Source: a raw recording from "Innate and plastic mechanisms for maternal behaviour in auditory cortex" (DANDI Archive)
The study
Pups away from the nest emit ultrasonic distress calls, and virgin females can learn to retrieve them while co-housed with a mother and litter. The authors imaged calcium in excitatory or inhibitory auditory cortex neurons of female mice during pure tones, recorded pup calls and calls morphed in tempo, to ask how much sensitivity to calls is innate and how experience and oxytocin shape it.

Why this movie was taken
It is one of many recordings made at stages around retrieval onset; nobody chose it for what it shows. Mouse NV115 (C57BL/6), a co-housed virgin tested every 12 h, was imaged in vivo 48 h before first retrieving. Calls with changed inter-syllable intervals were played; the file label reads p26 (listed as a prototype call) with 900, 2200 and 1400 ms, unexplained. Sound times are not stored. Two-photon imaging, one grey panel; excitatory neurons carry a calcium indicator (type not recorded) and brighten as calcium rises with firing. The clip is a 59.14 s excerpt (raw frames 343-576 of 1220, about 0.26 s apart), a 3-frame running mean (0.8 s), lightly smoothed, with fixed contrast, gamma 0.7 and no motion correction. Scale unknown; the picture may be rotated or mirrored.

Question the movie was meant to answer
Do excitatory neurons change brightness while tempo-morphed calls are played, and if so which cells, when and for how long?

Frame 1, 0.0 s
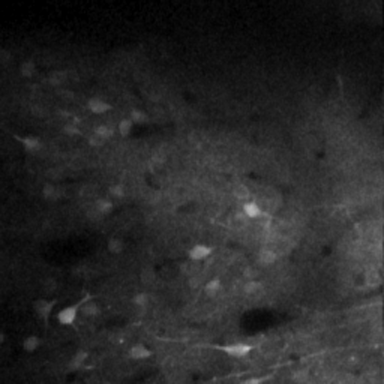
Excitatory neurons in the auditory cortex of a live female mouse carry a calcium indicator here. When such a neuron fires, voltage-gated channels let calcium into the cell body and the indicator brightens. It then fades over roughly a second as pumps and buffers clear the calcium, so brightness reports recent spiking with a lag. Excitatory neurons receive thalamic and local input, and nearby inhibitory cells, unlabelled here, limit how many respond. Pup calls are trains of syllables, and the experiment asks whether these neurons prefer the natural tempo in a virgin still 48 h from retrieving.

At this moment a few somata stand out, several with proximal dendrites, including one elongated cell with long processes running sideways. Most others are dim, and one beside the brightest central neuron shows a pale rim around a darker centre, as expected when indicator stays out of the nucleus. The diffuse glow between them is neuropil, the dendrites and axons of many cells, while the dark, sharply bounded gaps are probably blood vessels. One frame cannot separate firing from high expression: evenly filled bright cells may simply hold more indicator. This is therefore a baseline, and only a rise and decay will identify an active neuron.

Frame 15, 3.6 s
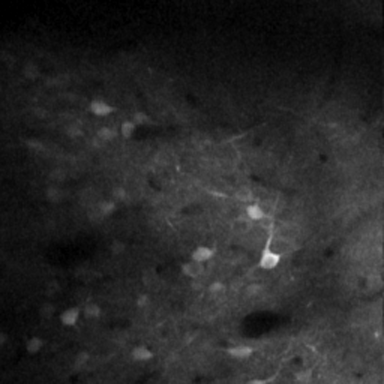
One excitatory neuron, barely visible for the first 2.3 s, has fired strongly. By 3.1 s its cell body and the thick dendrite rising past the brightest central neuron are bright, and they remain so at 3.6 s. The rim outshines the nucleus, as expected of calcium entering the cytoplasm. Spikes travelling back into the dendrite probably opened calcium channels there too, most likely during a burst. Neighbouring cell bodies and vessels stay recognisable despite a small tissue shift, so focus drift alone is unlikely. A dim ring-shaped neuron nearby rises more weakly.

Other cells peak at different times: the soma beside the upper vessel brightens with a thin process around 1.8 s, then fades. The elongated neuron and the lower-left neuron dim as their processes disappear, so their initial brightness was partly activity, not just high expression. Activity is sparse and staggered; without sound times, it cannot be assigned to a call.

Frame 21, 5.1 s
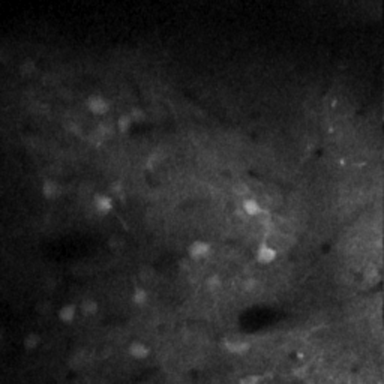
The strongly active neuron is probably clearing calcium after its burst. Its soma peaks at about 3.3 s and loses half of its rise in about 1.5 s, while the thick dendrite dims too, compatible with pumps and buffers removing calcium over a second or more. Much of this fall precedes the main movement of the brain, a shift that is clear by 4.9 s. From then the pale rim and darker nucleus give way to a more even, blurred profile, and the ring-shaped neuron beside the central soma fades from view, so the later part of the decay cannot be timed cleanly.

The elongated and lower-left neurons go on dimming along smooth curves that began at the first frame. This is what cells recovering from spikes fired before the clip would show. A neuron above the large dark gap on the sparsely labelled side brightens from about 4.4 s, roughly doubling by 5.1 s, with a thin process nearby. It may be firing or entering focus, because its rise overlaps the movement.

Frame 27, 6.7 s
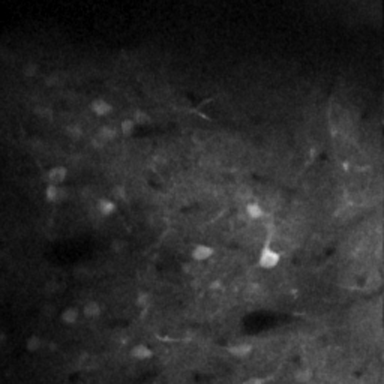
The neuron that burst earlier has probably fired again. Its soma falls until about 5.6 s, then climbs from 6.1 s and by 6.7 s is back at the level of its first peak, with the thick dendrite bright and a rim brighter than the nucleus. The brain returns from its displaced position between 6.1 and 6.4 s, so refocusing contributes. But this soma had already lost much of its signal before the largest displacement, so coming back into place cannot alone restore its peak. The adjacent central neuron stays much the same, so this is not a general gain in signal.

The neuron above the large dark gap remains about twice as bright as at the start once the tissue has settled, which favours firing over passage through focus. A second neuron farther from the central cell brightens with a thin process at 5.4 to 6.1 s, during the displacement, and a ring-shaped neuron beside it reappears as the tissue settles. Movement probably explains part of that exchange, although the ring is brighter by 6.7 s than before the shift and may be starting to fire.

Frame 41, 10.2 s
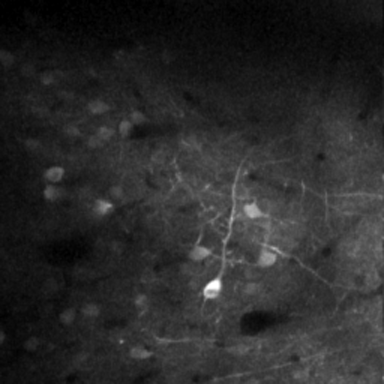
A second excitatory neuron, below and beside the earlier burst cell, has probably fired strongly. Its soma is faint until 8.4 s, slightly brighter at 9.0 s, then bright by 9.7 s and brighter still at 10.2 s, with a strong rim around a dimmer nucleus. Its long, unbranched-looking trunk with short side branches identifies it as a likely pyramidal cell with its apical dendrite lying near the imaging plane. The dendrite may have entered focus between 9.0 and 9.7 s, when a neurite also appears across the burst neuron. From 9.7 to 10.2 s, however, soma and dendrite brighten together while that neurite and nearby somata change little, which favours calcium entry driven by spikes spreading into the dendrite.

The burst neuron dims from 7.2 s onward, keeping its outline beside a steady central neighbour. This supports calcium clearance more than the earlier fade did, and so makes firing near 6.7 s likelier. The two cells peak seconds apart, but neither can be tied to a call.

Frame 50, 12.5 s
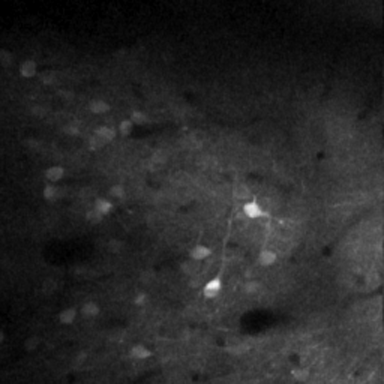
The central neuron, so far the steady neighbour used as a reference, has now probably fired itself. Its soma jumps in brightness between 10.2 and 10.8 s, about doubles by 11.3 s, then declines slowly but is still well above its earlier level at 12.5 s. That fast rise and slower fall fits a burst of spikes followed by calcium clearance. Its dendritic stubs and sideways process brighten with it, while the adjacent somata barely change. Fine neurites are replaced around 10.8 s and mostly lost by 11.8 s, when a round soma emerges far away. The tissue hardly shifts meanwhile, so many of these are probably dendrites or axons of other cells becoming active and quiet, though a small change of focus is not excluded.

The pyramidal cell below is recovering: its soma dims modestly while its apical dendrite fades much more. In cortical pyramidal cells imaged elsewhere, calcium signals rise and decay faster in dendrites than in somata [PMC6974354], which would explain the difference. This cell and the central neuron rose within about a second of each other; shared input is possible but untestable without sound times.

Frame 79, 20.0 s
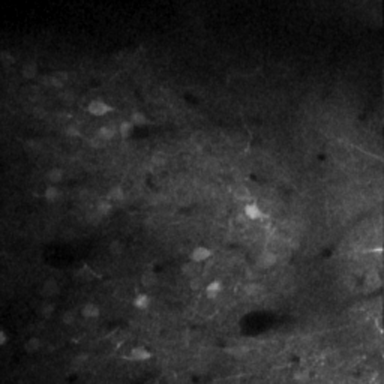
A third excitatory neuron, below and away from the central cell on the side of the large dark gap, has probably fired a burst while the two earlier active cells recover. Its soma is faint at 15.1 s, about three times brighter with short dendrites by 16.6 s, then loses half of that rise in about 2.3 s and dims through 20.0 s. Neighbouring somata and vessels hold their outlines, which favours calcium entry over refocusing.

The pyramidal cell and central neuron dim gradually over the whole 7.5 s, and the pyramidal cell's apical dendrite becomes faint well before its soma. This is slower than the one-second clearance I first gave, so a large calcium load, slow indicator or further spikes probably prolong the signal.

Scattered neurites also brighten and vanish while nearby somata stay steady and the tissue hardly moves. Some are probably active dendrites or axons of cells outside the plane. By 20.0 s a soma near the upper vessel brightens with a tapering process, perhaps beginning to fire.

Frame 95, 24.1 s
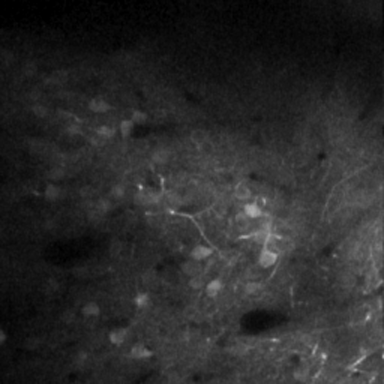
The first burst neuron, directly below the central cell, has probably fired again, more weakly than before. Only a blurred soma until 22.8 s, it shows its thick dendrite and side branches by 23.3 s, then a brighter soma and trunk at 24.1 s, with the rim again outshining the nucleus. The central neuron above it stays flat and the tissue hardly moves, so calcium entry is the likelier cause. A long, forked neurite also brightens from 23.3 to 24.1 s while nearby somata stay steady. It is probably an active dendrite of a cell outside the plane, though an axon is possible.

Earlier, a previously unseen soma below the third active neuron more than doubles between 21.0 and 21.8 s, with a process, then dims slowly. That fast rise and slow fall mark it as another neuron that has probably fired. The soma near the upper vessel is already fading by 20.2 s and is near its former level by 21.5 s, so its brightening was one brief event. At 21.2 to 22.0 s a process slants away from the pyramidal cell on a different course from its apical trunk. The soma does not brighten, so this is either another dendrite or a neurite passing over it, not a new burst.

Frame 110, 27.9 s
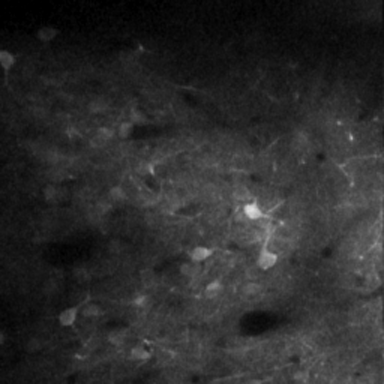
The central neuron has probably fired again, building up calcium in repeated steps. Its soma brightens between 25.3 and 26.9 s, holds until 27.6 s, and climbs again by 27.9 s, when its short dendrites also stand out, while two nearby somata change little before 27.6 s. Further spikes would explain the stepped rise better than one brief burst.

The first burst neuron fades by 25.3 s and stays dim until about 27.4 s, then its soma and trunk brighten by 27.9 s, in step with the central cell's second climb. The lower-left neuron, on the sparsely labelled side, also gains a brighter soma and process between 27.1 and 27.9 s. Several cells starting within half a second could share a drive, from sound, arousal or local connections.

The tissue stays nearly in place throughout. Around 26.1 s the forked neurite is lost, other neurites appear, and two distant somata emerge at the tissue edge and persist. A small change of depth cannot be ruled out, but activity in other cells probably explains much of this exchange.

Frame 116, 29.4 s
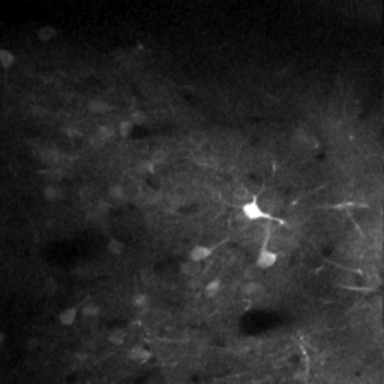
The central neuron is still firing, or has just done so strongly, pushing its calcium to the highest level seen so far. Its soma climbs from 27.9 s until about 28.7 s and fills so evenly that its nucleus cannot be told apart. It then stays bright to 29.4 s, though the display is saturated there, so its peak and any early decay are hidden. Its upper dendrite and the thick sideways one brighten over the same period, as expected if spikes spread back and open calcium channels there.

The first burst neuron rises with it. Its soma has about doubled from its 27.4 s level by 28.4 to 28.7 s, then starts to fall, as it did after its earlier bursts. The teardrop-shaped soma nearby and the pyramidal cell brighten slightly at the same moment, and a process extends from the teardrop-shaped cell. The two main cells therefore start together and differ mainly in how long the calcium stays high. A brief shared drive is plausible, followed by extra firing in the central cell alone. A slight change of focus could account for the small rises but not for the large ones, since the tissue hardly shifts.

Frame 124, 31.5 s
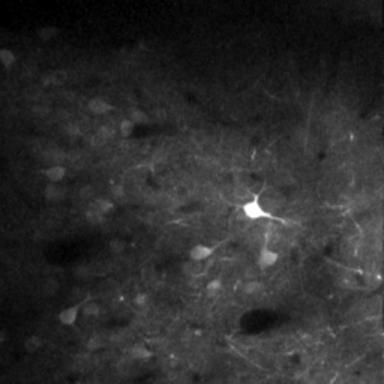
The central neuron still holds a high calcium load about two seconds after its climb, and has probably fired again. The saturated part of its soma shrinks slightly until about 30.7 s, then grows again by 31.5 s as its upper dendrites and sideways dendrite show longer segments. New calcium entry reaching the dendrites would explain both.

The first burst neuron is recovering. Its soma dims gradually and its trunk fades between 29.4 and 31.5 s, while the pyramidal cell stays steady. This fits calcium clearance without a new burst.

On the sparsely labelled side, three somata brighten together between about 30.5 and 31.2 s: one with a process, one with a tapering dendrite near the upper vessel, and the neuron above the large dark gap. Each rise is small and takes under a second, while other dim somata beside them do not change and the tissue hardly moves. A brief, shared burst of input is the likelier reading, although a slight change of depth could also favour these particular cells.

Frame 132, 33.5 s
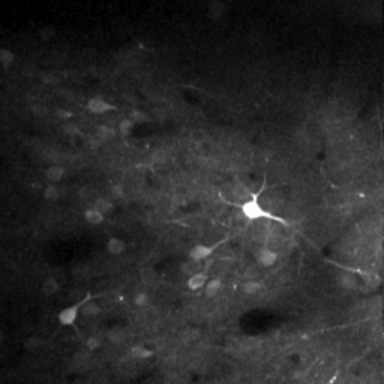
The central neuron is adding to its calcium load, so it is probably still firing. Its soma stays saturated, but the saturated part keeps widening until about 33 s, and its upper dendrites show longer segments by 32.3 to 32.8 s, as expected if spikes keep driving calcium into them. A thin line then links its sideways dendrite to the neurite beyond, so that neurite may belong to this cell.

The lower-left neuron has probably fired too. Its soma more than doubles within about a second around 32.0 s, its dendrites brighten with it, and it holds that level to 33.5 s while the dim soma beside it does not follow. The first burst neuron, directly below the central cell, loses its trunk while its soma dims slightly, continuing its recovery.

Between 31.7 and 32.3 s branched neurites are lost near the large vessel-like gap and a long straight one appears. By 33.5 s a ring-shaped neuron has emerged beside the steady pyramidal cell, and two fainter rings sharpen on the sparsely labelled side. The tissue hardly shifts, so these cells may be starting to fire, though focus cannot be excluded from so early a rise.

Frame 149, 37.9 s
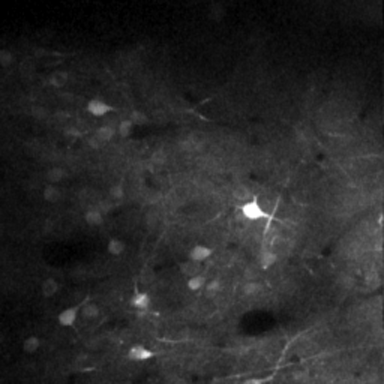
Several neurons fire within about a second of each other. The ring-shaped neuron flagged at 33.5 s brightens to about 34.3 s with its rim brightest, then loses half of that rise in about 2.3 s, while the pyramidal cell touching it changes little. A ring near the large dark gap and the soma near the upper vessel peak at 34.6 to 34.8 s, the latter more than tripling, and both then fade slowly. Such fast rises and slower falls in separate cells, with the tissue still, fit calcium entry and clearance better than refocusing. A shared input is possible.

Two neurons toward the lower-left cell follow. The lower one brightens from about 34 s to a peak near 36.4 s, then declines. The upper one, the third active neuron that burst near 16 s, shows processes from about 35.1 s and brightens sharply between 37.1 and 37.9 s, so it is probably firing again.

The central neuron remains saturated, but the saturated part shrinks a little and its upper dendrites shorten, suggesting that clearance has begun to win. By 37.1 s a straight process crosses its sideways dendrite. That process may be the trunk of the first burst neuron, directly below, whose soma stays dim, so a burst there is unlikely.

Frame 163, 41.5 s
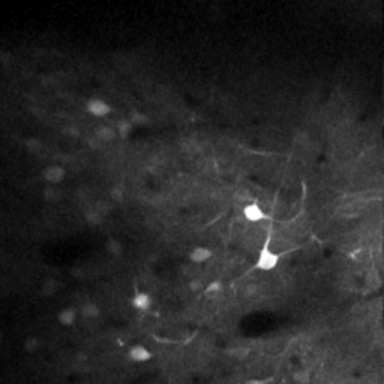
The first burst neuron, directly below the central cell, has fired its strongest burst so far. Its soma stays dim until 40.4 s, doubles by 41.0 s and is near saturation at 41.5 s, when its thick trunk and two thinner side dendrites also stand out. This looks like a pyramidal cell whose spikes drive calcium entry in the soma and spread into its dendrites. The brain shifts only after about 41.2 s, once most of the rise is done, so movement did not create it. The trunk now runs unbroken across the central neuron's sideways dendrite, supporting my guess that the straight process belongs to this cell.

The central neuron remains bright, but its saturated part has shrunk since 37.9 s, so its calcium is slowly easing. The two neurons toward the lower left separate. The upper keeps rising to about 40.2 s, while the lower declines, compatible with calcium clearance. The upper one's fall between 40.7 and 41.5 s is abrupt and overlaps the start of the shift, so defocus probably adds to it.

The soma beside the upper vessel brightens with a thin process around 39.7 to 40.2 s and is dim again by 41 s. It did the same near 1.8 s, and the tissue was still this time, so a brief firing event is likely.

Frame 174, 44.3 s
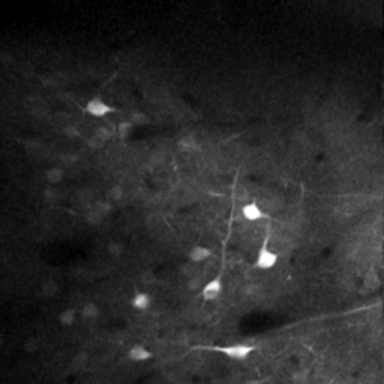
The pyramidal cell that fired near 10 s, lying between the first burst neuron and the lower-left pair, has probably fired again. Its soma is small and dim until 43.5 s, then more than doubles by 44.3 s, with a bright rim around a darker nucleus and the same long apical trunk. The brain is moving back from its shift, so the trunk may partly be coming into focus. But the two brightest neurons keep their outlines and the teardrop-shaped soma does not brighten, which favours calcium entry.

Two other neurons rise at nearly the same time. The elongated neuron beyond the large dark gap climbs from 42.2 s to more than three times its earlier level by 44.3 s, with its processes filling. The soma near the upper vessel brightens by more than half between 43.0 and 44.3 s and gains dendrites. Both probably fired, although the returning tissue makes their exact onsets uncertain. Three cells rising within about a second may share an input or an arousal-linked drive.

The first burst neuron stays near saturation while its side dendrites fade by about 43.3 s, compatible with faster dendritic clearance or defocus.

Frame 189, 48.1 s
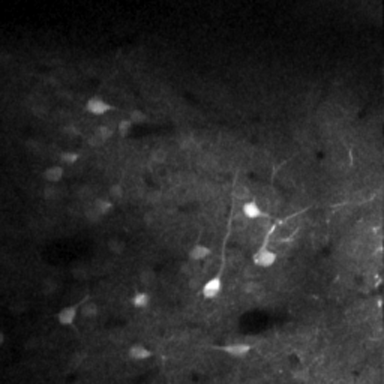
The pyramidal neuron that began firing again near 44.3 s has probably kept firing, since its calcium builds to a peak near 47 s. Its dark nucleus is hard to see by 46.1 s, and its soma stays near saturation to 48.1 s. Its apical trunk thins after 46.9 s while the soma stays bright, which suggests faster dendritic clearance or the trunk leaving focus.

Three strongly loaded cells are now recovering. The first burst neuron leaves saturation by about 45.3 s and is clearly dimmer by 47.6 s. The central neuron's saturated area shrinks to a remnant by 48 s, so its long elevation is at last easing. The elongated neuron peaks at 44.8 s and loses half of its rise in about two seconds. That is a single rise and decay, as expected of a burst and its clearance. The branches that brighten beside the first burst neuron's trunk by 48.1 s, as its soma dims, may be its own dendrites or another cell's.

Two somata between the upper vessel and the large dark gap brighten within a second around 46.6 s, then fade over two seconds or more, and the lower-left neuron doubles with its dendrites near 45.6 s. With the tissue nearly still, brief firing is likelier than refocusing.

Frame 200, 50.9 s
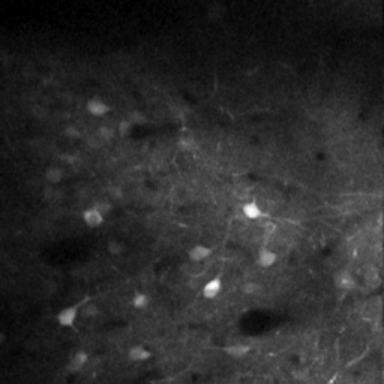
The network's strongest cells are clearing calcium while others start. The first burst neuron, directly below the central cell, dims steadily from 48.1 to 50.9 s and its trunk fades more, without a new rise. The pyramidal neuron likewise loses most of its trunk while its soma dims only slightly. This fits calcium falling sooner in a dendrite than in a cell body. The central neuron has left saturation by about 50 s, so its long elevation can be seen to decline, apart from a small upturn near 50.7 s that may be renewed firing. The elongated neuron keeps fading.

The lower-left neuron has probably fired again: its soma about doubles between 48.1 and 49.2 s, its dendrites fill and it stays bright. The soma below it then more than doubles between 49.4 and 50.4 s and begins to fade, a brief event of its own. A ring-shaped neuron above the large dark gap brightens from about 50.1 s and is much brighter by 50.9 s, with its rim outshining its nucleus, as in early cytoplasmic calcium entry. The tissue hardly shifts and the dim somata around these cells hold steady, so firing is likelier than refocusing.

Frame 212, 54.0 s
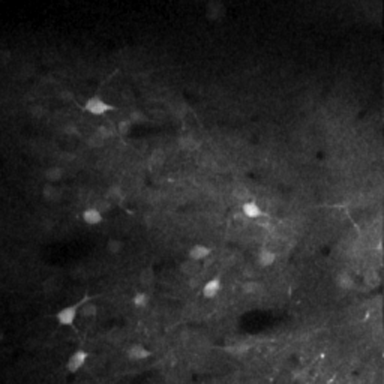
The ring-shaped neuron above the large dark gap has fired. It reaches about four times its earlier level at 52.0 s, when its nucleus has filled in, then declines slowly and is still bright at 54.0 s, while the neuron touching it stays dim. Calcium spreading through the whole soma would hide the dark centre.

Two more cells follow. The neuron just below the lower-left cell, already active near 50 s, fades to about 53.0 s and then more than doubles by 54.0 s, while the lower-left cell beside it stays at a similar level. The soma near the upper vessel also brightens abruptly between 53.5 and 54.0 s as several thin dendrites appear with it, probably another burst. The tissue hardly shifts, so refocusing would have to pick out these cells alone.

Recovery continues elsewhere. The pyramidal neuron and the first burst neuron below the central cell both dim, compatible with calcium clearance, and the central neuron, no longer saturated, continues down. A long straight neurite passing the upper vessel appears around 52.5 s and fades by 54.0 s, probably a brief event in a process of a cell outside the plane.

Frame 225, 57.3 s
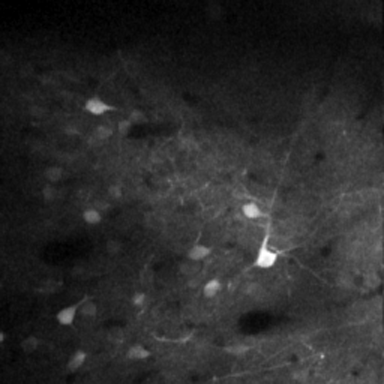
The first burst neuron, directly below the central cell, has fired another strong burst, about 16 s after that of 41 s. Its soma stays dim until 56.3 s, so the earlier calcium load had largely cleared. By 56.8 s its rim is bright around a darker nucleus, as expected of early cytoplasmic calcium entry, and by 57.3 s the soma is close to saturation. Its apical trunk, now seen running past the central neuron, and several thinner dendrites brighten too, probably as spikes spread into them. The tissue holds its position throughout, and neighbouring somata hardly brighten, so neither body movement nor refocusing is needed to explain the burst.

Fine neurites brighten widely at the same time, and a curved one near the lower-left pair returns, resembling the one lost around 43 s. They may be dendrites or axons of cells driven together with this one.

The soma near the upper vessel peaks at about 55 s and then stays well above its earlier level to 57.3 s as its thin dendrites fade, so its response was sustained. The neuron below the lower-left cell, the ring-shaped neuron and the central neuron all dim, compatible with calcium clearance.

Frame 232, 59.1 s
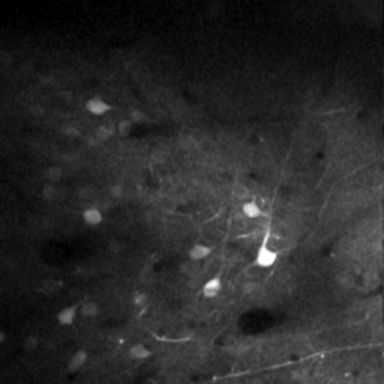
The pyramidal neuron beside the burst cell, which fired near 10 s and again near 44 s, has probably started a third burst. Its soma fades until about 58.1 s, then brightens steeply to 59.1 s with its upper pole and rim brightest, and its long apical trunk emerges from 58.4 s. The tissue shifts only slightly and the teardrop-shaped neighbour rises only a little, which favours calcium entry.

The central neuron has also fired again. After its long decline its soma brightens between 57.3 and 58.1 s, about half a second or more after the burst cell below it, and stays up. The ring-shaped neuron above the large dark gap begins a second rise from about 58.4 s. The burst cell stays saturated, so continued firing cannot be told from slow clearance. Its thin lower side dendrite fades by 57.9 s while its trunk stays bright. Short neurites appear across that trunk by 58.6 s, while the lower-left neuron keeps dimming and loses its process.

The burst cell and the pyramidal neuron also fired one after the other near 41 to 44 s. The brain shifted between those two bursts but not before this pair, so movement is not a common trigger. Shared input is possible, but neither pair can be tied to a call.

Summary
Excitatory neurons in auditory cortex turn spikes into slower calcium signals: channels open, the indicator brightens, and pumps and buffers clear the calcium over seconds. Here most active cells rose within about one to two seconds and lost half of the rise in two to five. Activity was sparse and staggered, and the same few cells fired repeatedly. The first burst neuron, directly below the central cell, rose near 3, 6.7, 24, 28, 41 and 57 s, most strongly the last two times. The pyramidal cell fired near 10, 44 and 59 s. The central neuron fired near 11 s, built up in steps from 25 s, was saturated from about 28.5 s, eased from the late thirties, left saturation by about 50 s and rose again near 57.5 s.

Many smaller responses joined them, including a group near 34 s, the elongated neuron near 44 s and the ring-shaped neuron above the large dark gap near 52 s. Apical trunks often dimmed before somata. The brain clearly shifted sideways only at about 2-7 s and 41-44 s. Elsewhere it was nearly still, so most risings and fadings, of neurites too, are probably activity, although small changes of depth cannot be excluded.

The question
The movie answers this partly. Excitatory neurons do change brightness, each mostly on its own schedule. The clearest are the pyramidal cell (10 s, slow decay to about 20 s; 44 to beyond 54 s; 59 s), the central neuron (11 s, falling by half in 2.6 s; then 25 s to the end) and the first burst neuron (3 and 6.7 s; 28 s; 41-52 s; 56.6 s to the end). The frames at 12.5, 31.5, 44.3 and 59.1 s show these against steadier neighbours. The rises I could count were no more clustered in time than chance would give. Whether calls caused the changes is not answered: sound times are missing, and there is no silent or natural-tempo comparison. Saturation limits the durations of the strongest events. Tempo preference cannot be judged.

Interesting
1. Each of the pyramidal cell's three bursts came about 2-3 s after a rise in the first burst neuron (6.7 then 10 s; 41 then 44 s; 57 then 59 s), but three other rises were not followed by a burst. Movement does not explain it, since the last pair came with the tissue still. Shared input or chance could. Confidence is low: in another recording of this field the pyramidal cell rose without a matching burst. Test: repeat trials with sound, pupil and motion recorded, against shuffled timing.

2. The central neuron held high calcium for over 20 s, although it cleared its 11 s event in a few seconds. Its saturated area grew again near 31-33 s, which favours continued firing over slow clearance alone. In another recording of the same field it again stayed high for about 20 s, after two ordinary events. The elevation is clear; indicator overload remains possible. Test: unsaturated imaging with targeted electrical recording of the same cell.

3. Neurites brightened while nearby somata stayed steady (forked neurite, 23-24 s). Most rose faster than they fell, like calcium signals, and did so equally when the tissue was still. A partly similar set lit up near 10, 45 and 57 s. They are probably dendrites or axons of cells outside the plane: in visual cortex layer 5, only 1.4% of apical tuft events lacked a somatic one [PMC6974354]. Confidence is moderate, since refocusing is not excluded. Test: fast volumetric imaging with a calcium-insensitive red marker, tracing each neurite to its soma.

